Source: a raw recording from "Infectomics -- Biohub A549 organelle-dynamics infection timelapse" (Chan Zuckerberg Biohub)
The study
The archive collects live 3D timelapses of A549 human lung adenocarcinoma cells carrying fluorescent reporters, uninfected or infected with a flavivirus, on a light-sheet and label-free microscope, to follow organelles during infection. With this marker there are 16 Zika fields (well B2) and 4 uninfected fields (well A2).

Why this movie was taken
It is one Zika field (MOI 5) of many, not chosen for what it shows; fields of one well may overlap. Left: fluorescence, green = SEC61B (endoplasmic reticulum), magenta = pAL17 (viral infection reporter). The archive labels the wells G3BP1; SEC61B is inferred from the plate name and signal pattern. From general knowledge, not the record, such sensors are ER-anchored and move into the nucleus once the viral protease cuts them. Right: label-free phase, one plane, same field. 67 frames, 30 min apart, 3 to 36 h after infection (taking the archive's 'hours post perturbation' as the first frame); 0.227 µm per pixel. Fluorescence is a projection that may miss part of the cells' depth, gamma 0.7, fixed contrast; bright parts can saturate. Bleaching, drift and focus are uncorrected.

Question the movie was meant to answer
Do the reporter's location, the ER marker's pattern and the cells' shape change over this period, and if so when and in which cells?

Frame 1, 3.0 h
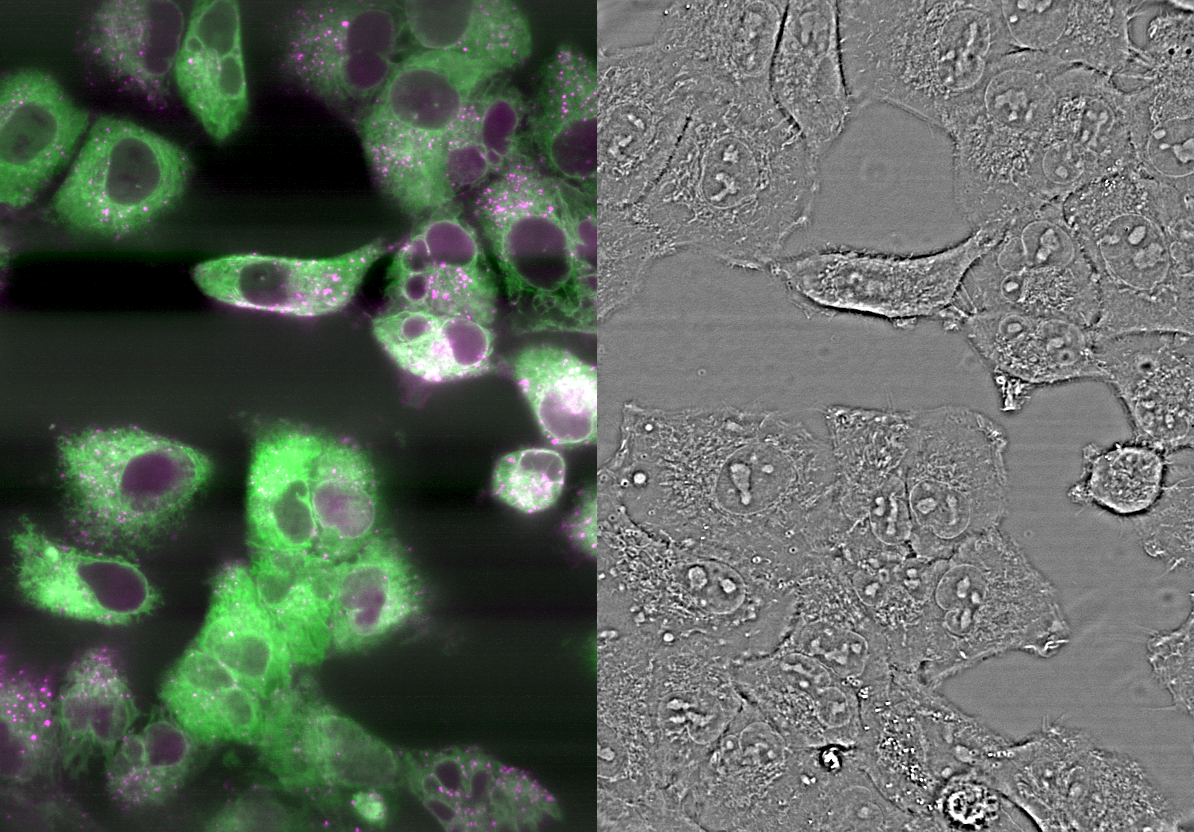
These are A549 lung epithelial cells, growing as flat islands with bare substrate between them. SEC61B sits in the ER membrane, where the translocon feeds new proteins into the secretory pathway, and here it marks a reticulum that fills the cytoplasm and continues into the nuclear envelope. Zika depends on that organelle: in other work, its polyprotein is made and cut at the ER, which is then remodelled into replication compartments. The pAL17 reporter should report the viral protease, with cleavage freeing a fragment that enters the nucleus.

At 3 h the cells look largely unperturbed. Most are well spread, with clear nucleoli and granular cytoplasm, and no consistent ER clearing or collapse is visible. SEC61B brightness varies widely between cells, probably reflecting expression and thickness. pAL17 lies in cytoplasmic puncta, perhaps lysosomes or aggregates, but many nuclei already carry a faint diffuse signal. Protease activity this early would be surprising, so this is more likely baseline leakage; infection must be read as a rise within each cell.

Some cells have lobed or multiple nuclei, outlined by SEC61B. One compact, rounded cell still has an ER-rimmed nucleus, which argues against metaphase; it may be stressed or poorly attached. None of this can yet be assigned to virus.

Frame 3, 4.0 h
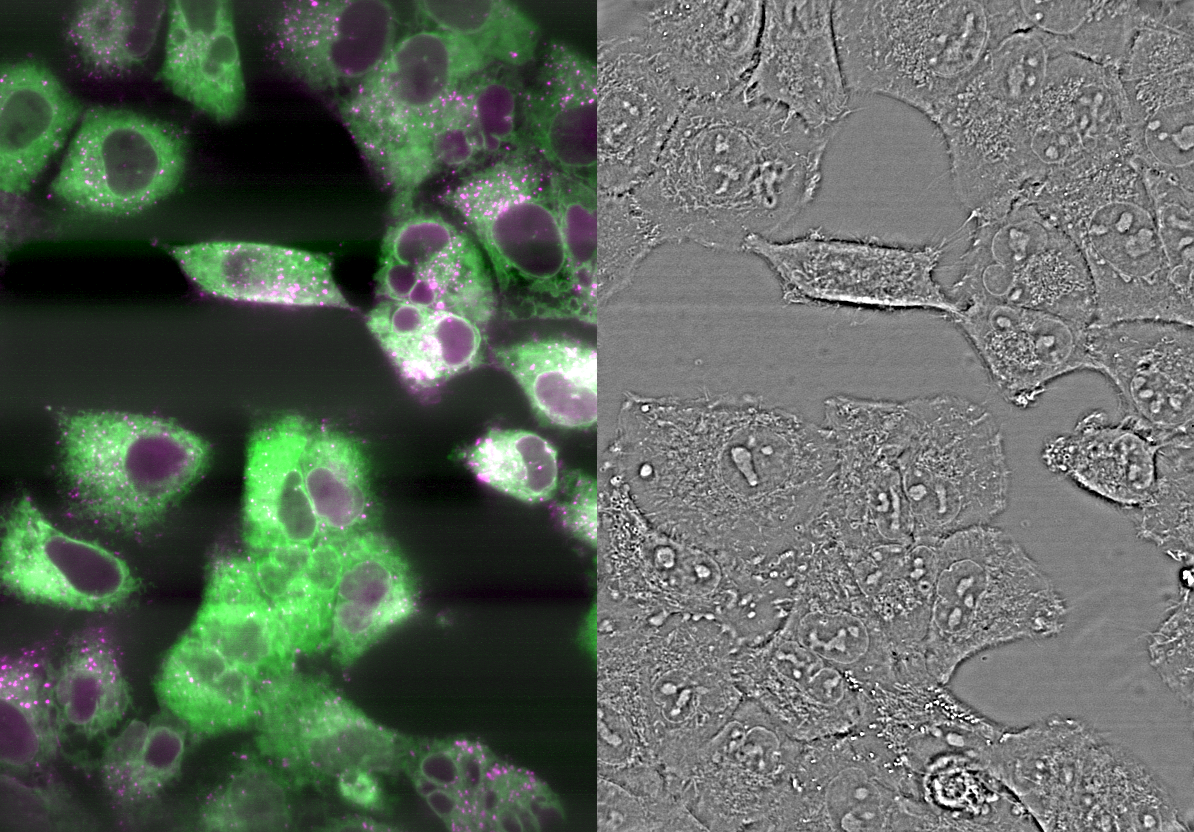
The infection readout has not moved, and the visible changes are ordinary adhesion and motility. The compact cell flagged at 3 h is re-spreading: it becomes angular by 3.5 h, then elongates against its neighbour by 4 h, with its lobed or paired nuclei at one end and ER and pAL17 puncta filling the other. That weakens the idea of a dying cell; it may be re-attaching after division or after transient detachment, though no division was seen.

The spindle-shaped cell lets go of its upper neighbour. Its tapered process is withdrawn within the first half hour, leaving a blunt end with thin retraction fibres, while the cell body shifts the opposite way. Actomyosin contraction with adhesion release probably drives this.

SEC61B still forms a continuous reticulum and nuclear rim, and no cell shows a convincing rise in nuclear pAL17. In other work, flavivirus protease is generally scarce this early, so the nuclear haze still looks like baseline.

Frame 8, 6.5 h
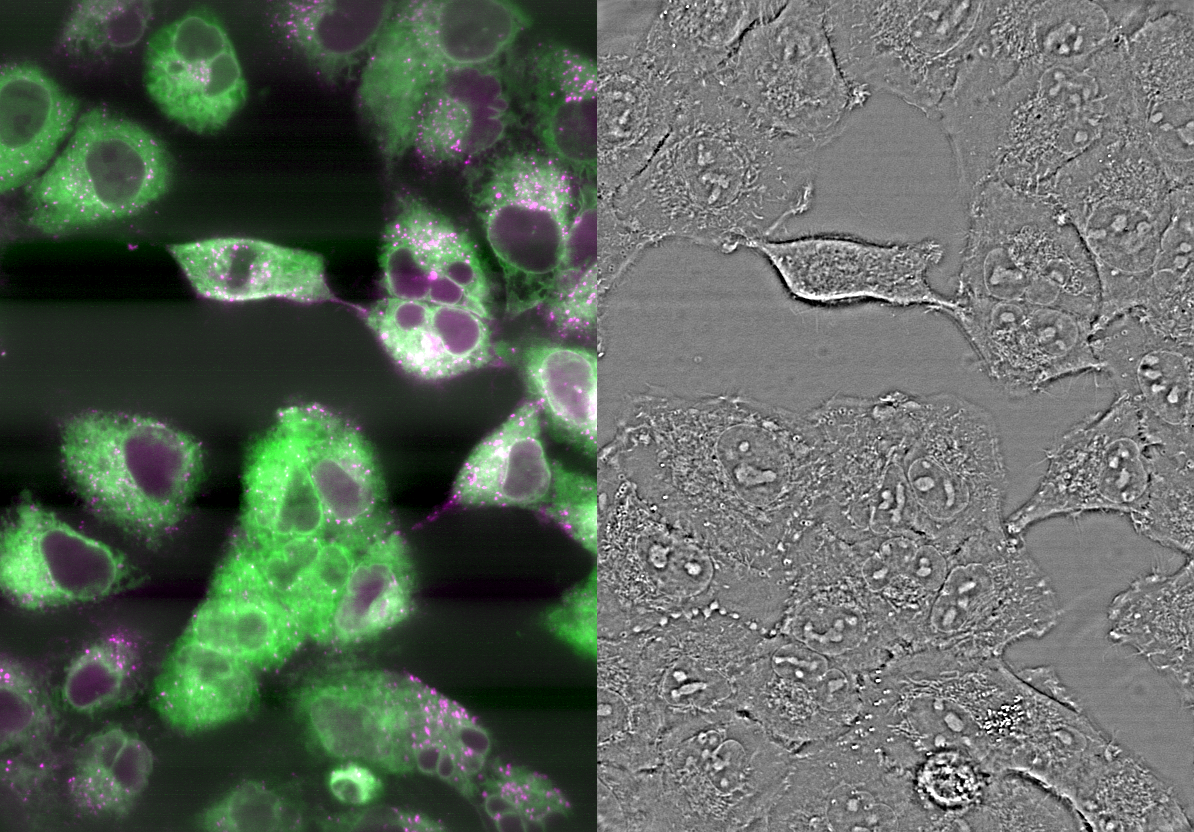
The infection readout still has not moved, but one cell is probably entering mitosis while others re-spread and crawl. The spindle-shaped cell stays stretched until 6 h with an intact SEC61B-rimmed nucleus. By 6.5 h that rim is gone, a dark ER-free bar lies in its place and the free end has shortened, as expected when the envelope breaks down and chromosomes align before rounding. A thin pAL17-bearing strand still links it to its neighbour.

The formerly compact cell is polygonal by 5 h and triangular by 6 h, then by 6.5 h reaches the central island with a thin process. Its SEC61B signal dims from near saturation as it spreads, as expected when a thick cell flattens. Its bilobed nuclear outline becomes one smoother oval, so the "paired nuclei" were probably one folded nucleus that opened as the cell flattened. The process carries pAL17 but little SEC61B, so some reporter probably sits outside the bulk ER, perhaps in endosomes or plasma membrane.

The upper SEC61B-rich cell with a lobed nucleus withdraws its pointed end by 6.5 h, which fits adhesion release followed by contraction. Nuclear pAL17 shows no sustained rise, and no ER collapse is evident.

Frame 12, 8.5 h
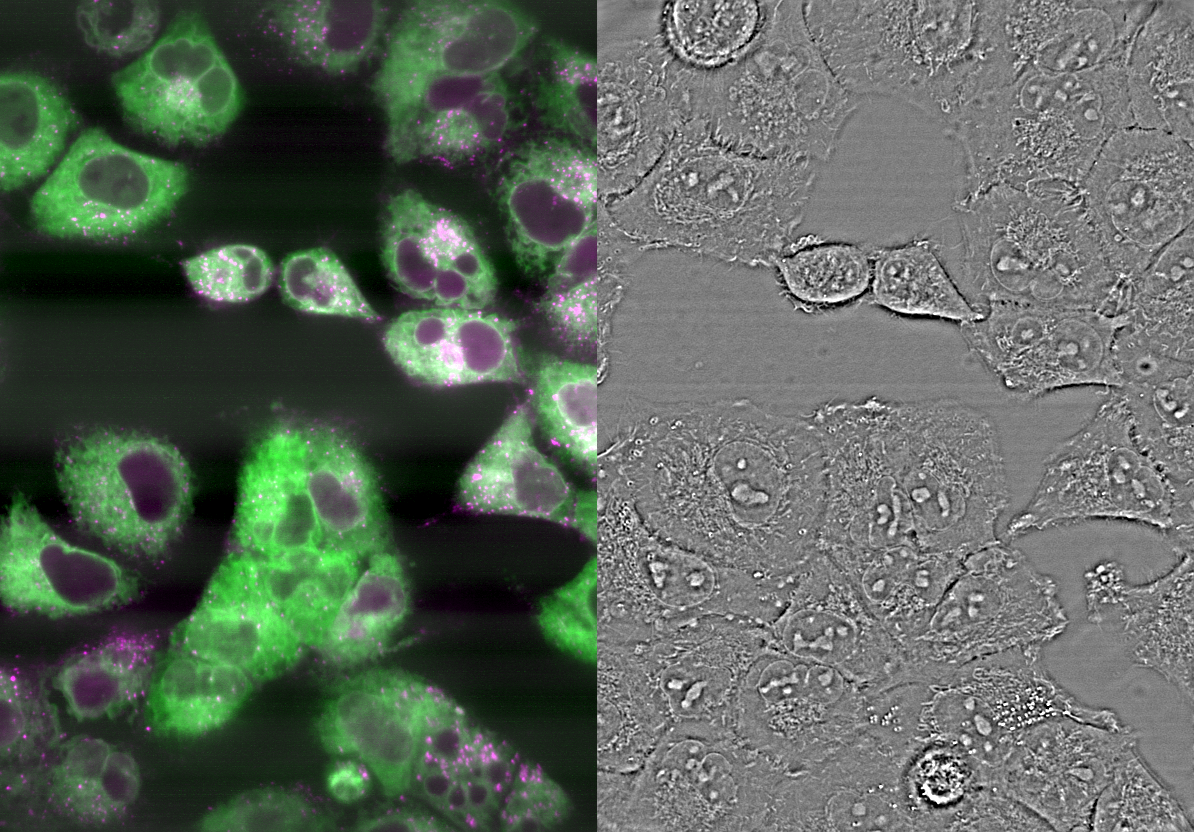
The spindle-shaped cell completes mitosis. By 7 h it is an oval held by fine retraction fibres, with SEC61B-labelled ER wrapped around a dark central bar, probably the metaphase plate with the ER excluded from the spindle region. By 7.5 h two ragged daughters are joined by a narrow bridge. Anaphase and furrowing fell between frames, and the ragged edges probably reflect cortical blebbing as mitotic tension relaxes. The daughters smooth and extend outward by 8.5 h, and SEC61B again outlines nuclei, consistent with ER membranes resealing the envelopes.

A second cell, at the upper border, rounds by 8 h, possibly entering mitosis, though its chromosomes are not resolved. Cycling therefore continues in this well, but this does not show whether these cells are infected. In the upper cell with a lobed nucleus, SEC61B is by 8.5 h somewhat denser between the lobes, with pAL17 puncta among it; this may simply be the ER crowded around the centrosome. Nuclear pAL17 shows no sustained rise elsewhere, and interphase ER remains reticular.

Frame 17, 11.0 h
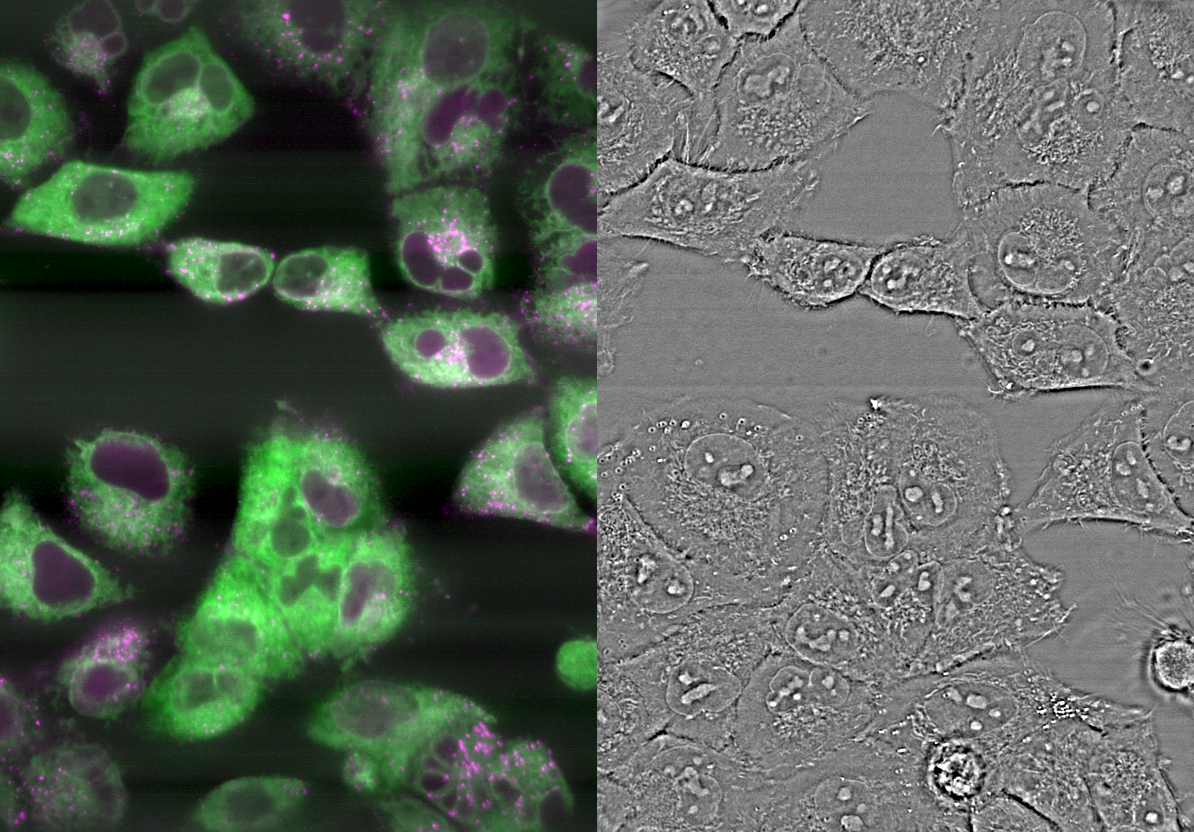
Cells keep dividing, still with no infection signal. The cell that rounded at the upper border was indeed in mitosis: it is cleft at 9 h, forms two elongated daughters by 9.5 h, and these flatten by 11 h. The earlier daughters stay pressed together while their nuclei swell and smooth inside SEC61B rims, as expected when chromatin decondenses and import resumes in G1. The outer daughter extends until it meets the SEC61B-rich cell beyond, partly closing the gap.

A spread cell at the lower right border rounds abruptly between 9.5 and 10 h, leaving retraction fibres on the substrate. By 11 h the body in view is clearly smaller, with a blebbing edge, which fits one daughter soon after division, although the rest lies outside the field and chromosomes are unresolved.

Ring-like vesicles line the free edge of the large left cell, perhaps macropinosomes. Uninfected cells in the companion well carry similar rings, so they are not a sign of virus; the ER is not visibly vacuolated. pAL17 remains punctate with only baseline nuclear haze, and no sustained nuclear rise indicates protease activity yet.

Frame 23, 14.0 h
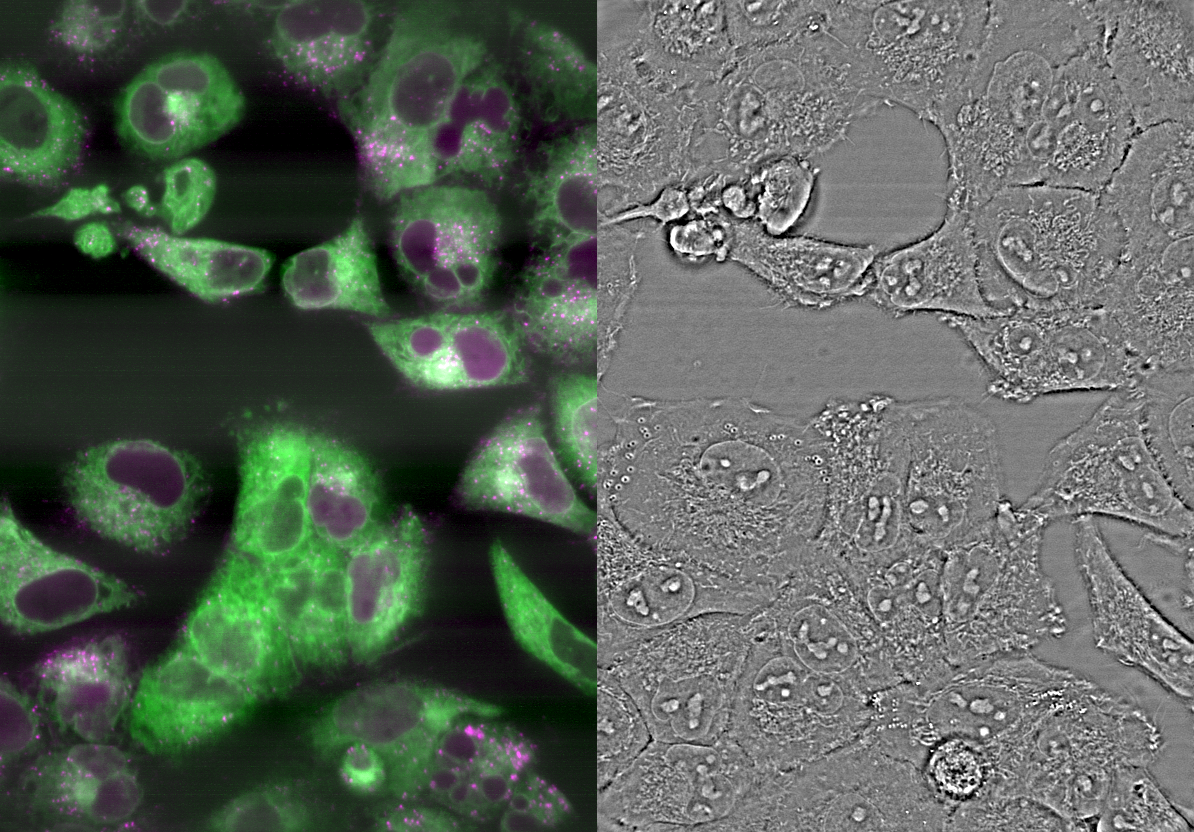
A SEC61B-rich cell left of the upper gap, beside the lobed upper cell, leaves interphase. Its nuclear rim fades by 12.5 h as it contracts, and by 13 h it is round, with an ER-free ring around a small central patch. That is probably a chromosome rosette seen along the spindle axis. By 14 h it has split into unequal pieces, one tailed. Violent blebbing during division, a failed or multipolar division, and apoptotic fragmentation remain possible.

The ball at the right border is already a tapered, spread cell by 11.5 h. This favours mitotic exit over death, though no sibling is identified. Another rounded body, on the lower island, stays compact throughout. Its SEC61B brightens and by 13-14 h rings a dark, nucleus-like centre, so a poorly attached or stressed cell is as likely as a dying one. The first daughters pull apart as they spread.

In the upper cell with a lobed nucleus, the loose ER concentration between the lobes condenses into a tight juxtanuclear patch between 12 and 13 h, reaching about four times the cell's typical SEC61B level. This could be early viral ER remodelling gathering at the centrosome, but nuclear pAL17 has not clearly risen, so infection remains unproven.

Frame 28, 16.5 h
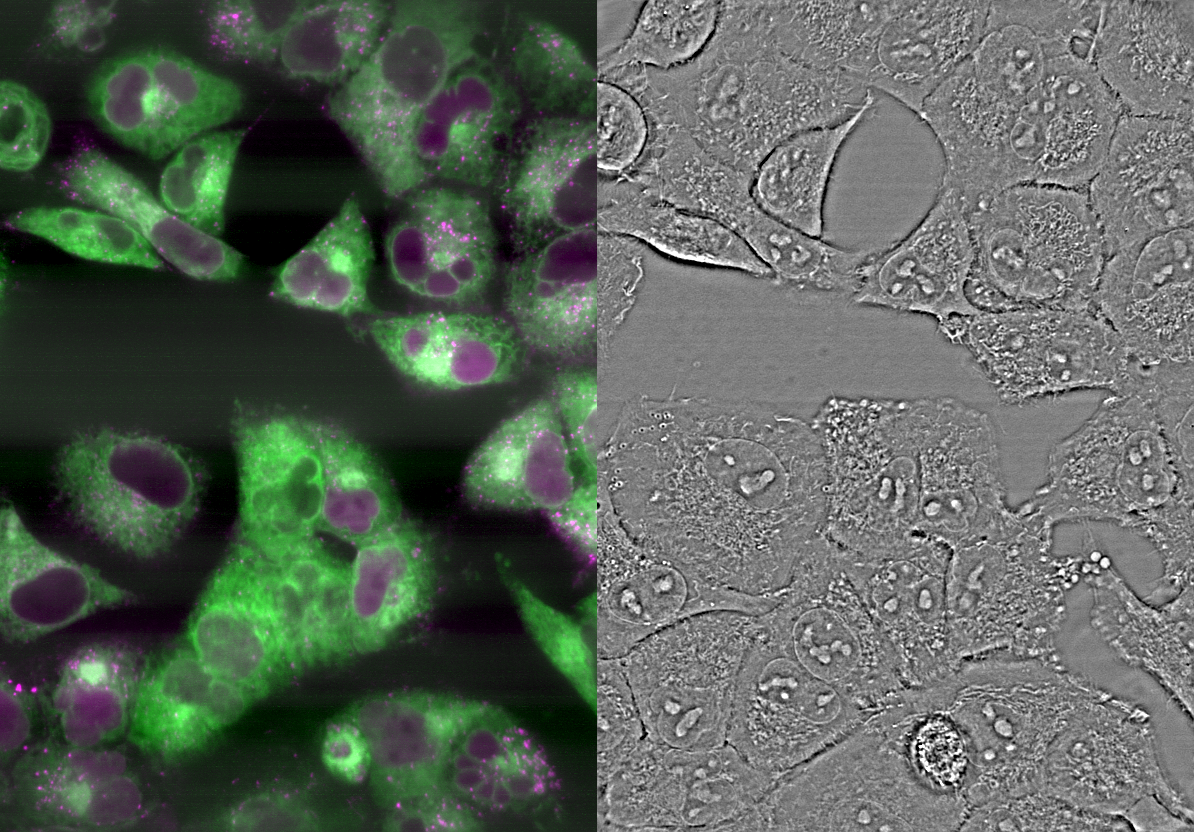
Several cells now gather their ER beside the nucleus, and this looks like the first plausible sign of infection. The lobed upper cell keeps its SEC61B patch. A similar patch brightens steadily from about 15 h in the triangular cell below the gap, the inner daughter of the 7.5 h division, and another forms in a lower-left cell. Nuclear pAL17 rises with it: from below or near the surrounding cytoplasm's level at 13 h to slightly above it by 16.5 h in the triangular cell, the cell below it and two cells on the island's right flank, as protease cleavage would predict. In the lobed cell the rise is not yet clear. In other work, Zika infection gathers Sec61β-rich ER into a dense perinuclear zone that overlaps viral RNA (PMC7708840). Most other cells keep a spread reticulum. The triangular cell's oval nucleus also folds at 15.5-16 h, but its deepest notch lies on the side away from the patch, so the ER mass is not simply denting it.

The division left of the small gap succeeds: its fragments resolve into two main bodies by 14.5 h, and two nucleated daughters spread by 16.5 h. The pieces at 14 h were therefore mostly violent blebs, not apoptotic fragmentation. A left-border cell rounds from 15.5 h, perhaps entering mitosis. The compact lower body remains rounded, its fate unclear.

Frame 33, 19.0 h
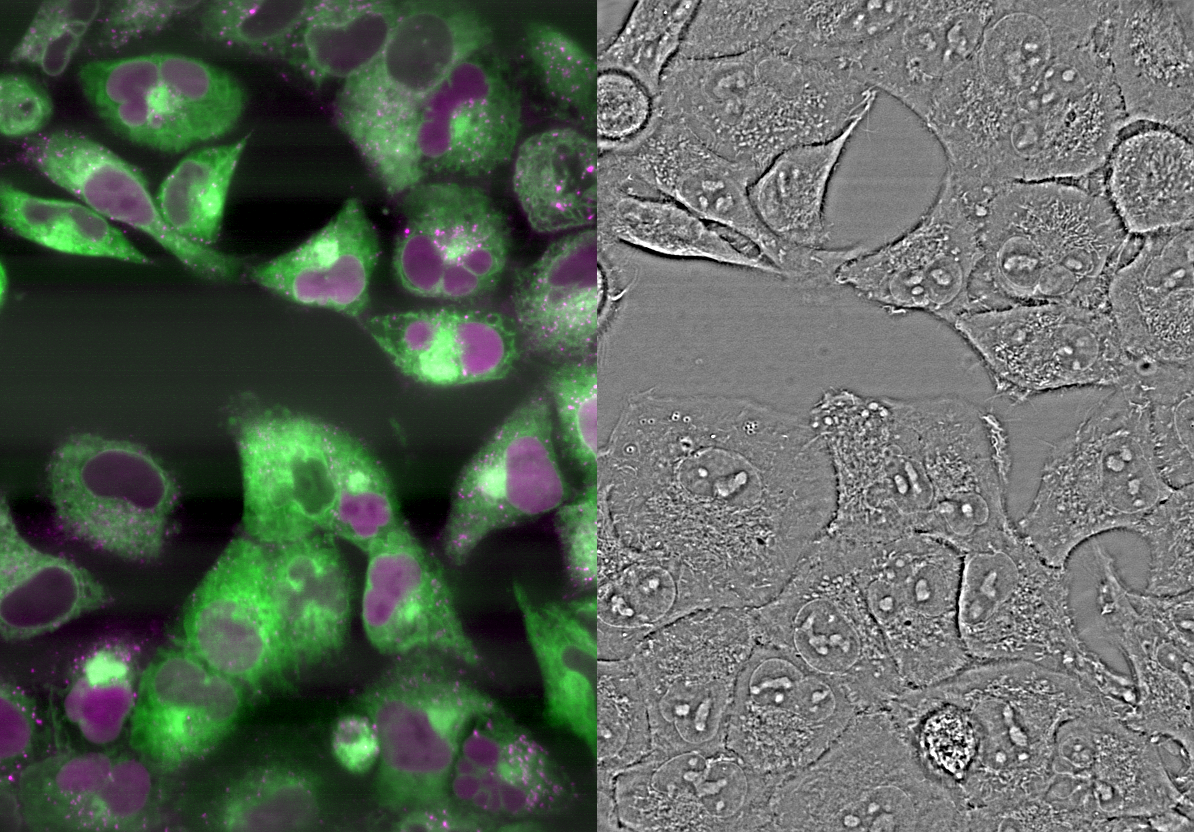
Infection now becomes convincing in a subset of cells, as ER consolidation and nuclear reporter rise together. In the triangular cell, the cell just below it, the right-hand cell across the gap and a lower-left cell, SEC61B packs into denser juxtanuclear patches while nuclear pAL17 climbs gradually, consistent with viral protease freeing the reporter fragment. By 19 h the nucleus exceeds its surrounding cytoplasm 1.6- to 2-fold in the first two cells and in two small cells on the right flank of the central island. The triangular cell's sister from the 7.5 h division also begins to fill its nucleus by 17-18 h, so both daughters are affected. The triangular cell's nucleus is now concave beneath its patch and still notched on the far side. These patches are probably replication compartments: in other work, Zika replication vesicles in A549 cells cluster on one side of the nucleus, at the microtubule-organizing centre, in an aggresome-like response (PMC13288479). SEC61B alone cannot separate the two. The island-tip cell and the large left cell keep spread reticulum and little nuclear pAL17, arguing against a field-wide brightness change and suggesting staggered infection.

A right-border cell rounds by 19 h, possibly entering mitosis. The left-border cell remains round after about 3.5 h without visible division, so delayed mitosis or stress is now likelier. The compact lower body stays rounded.

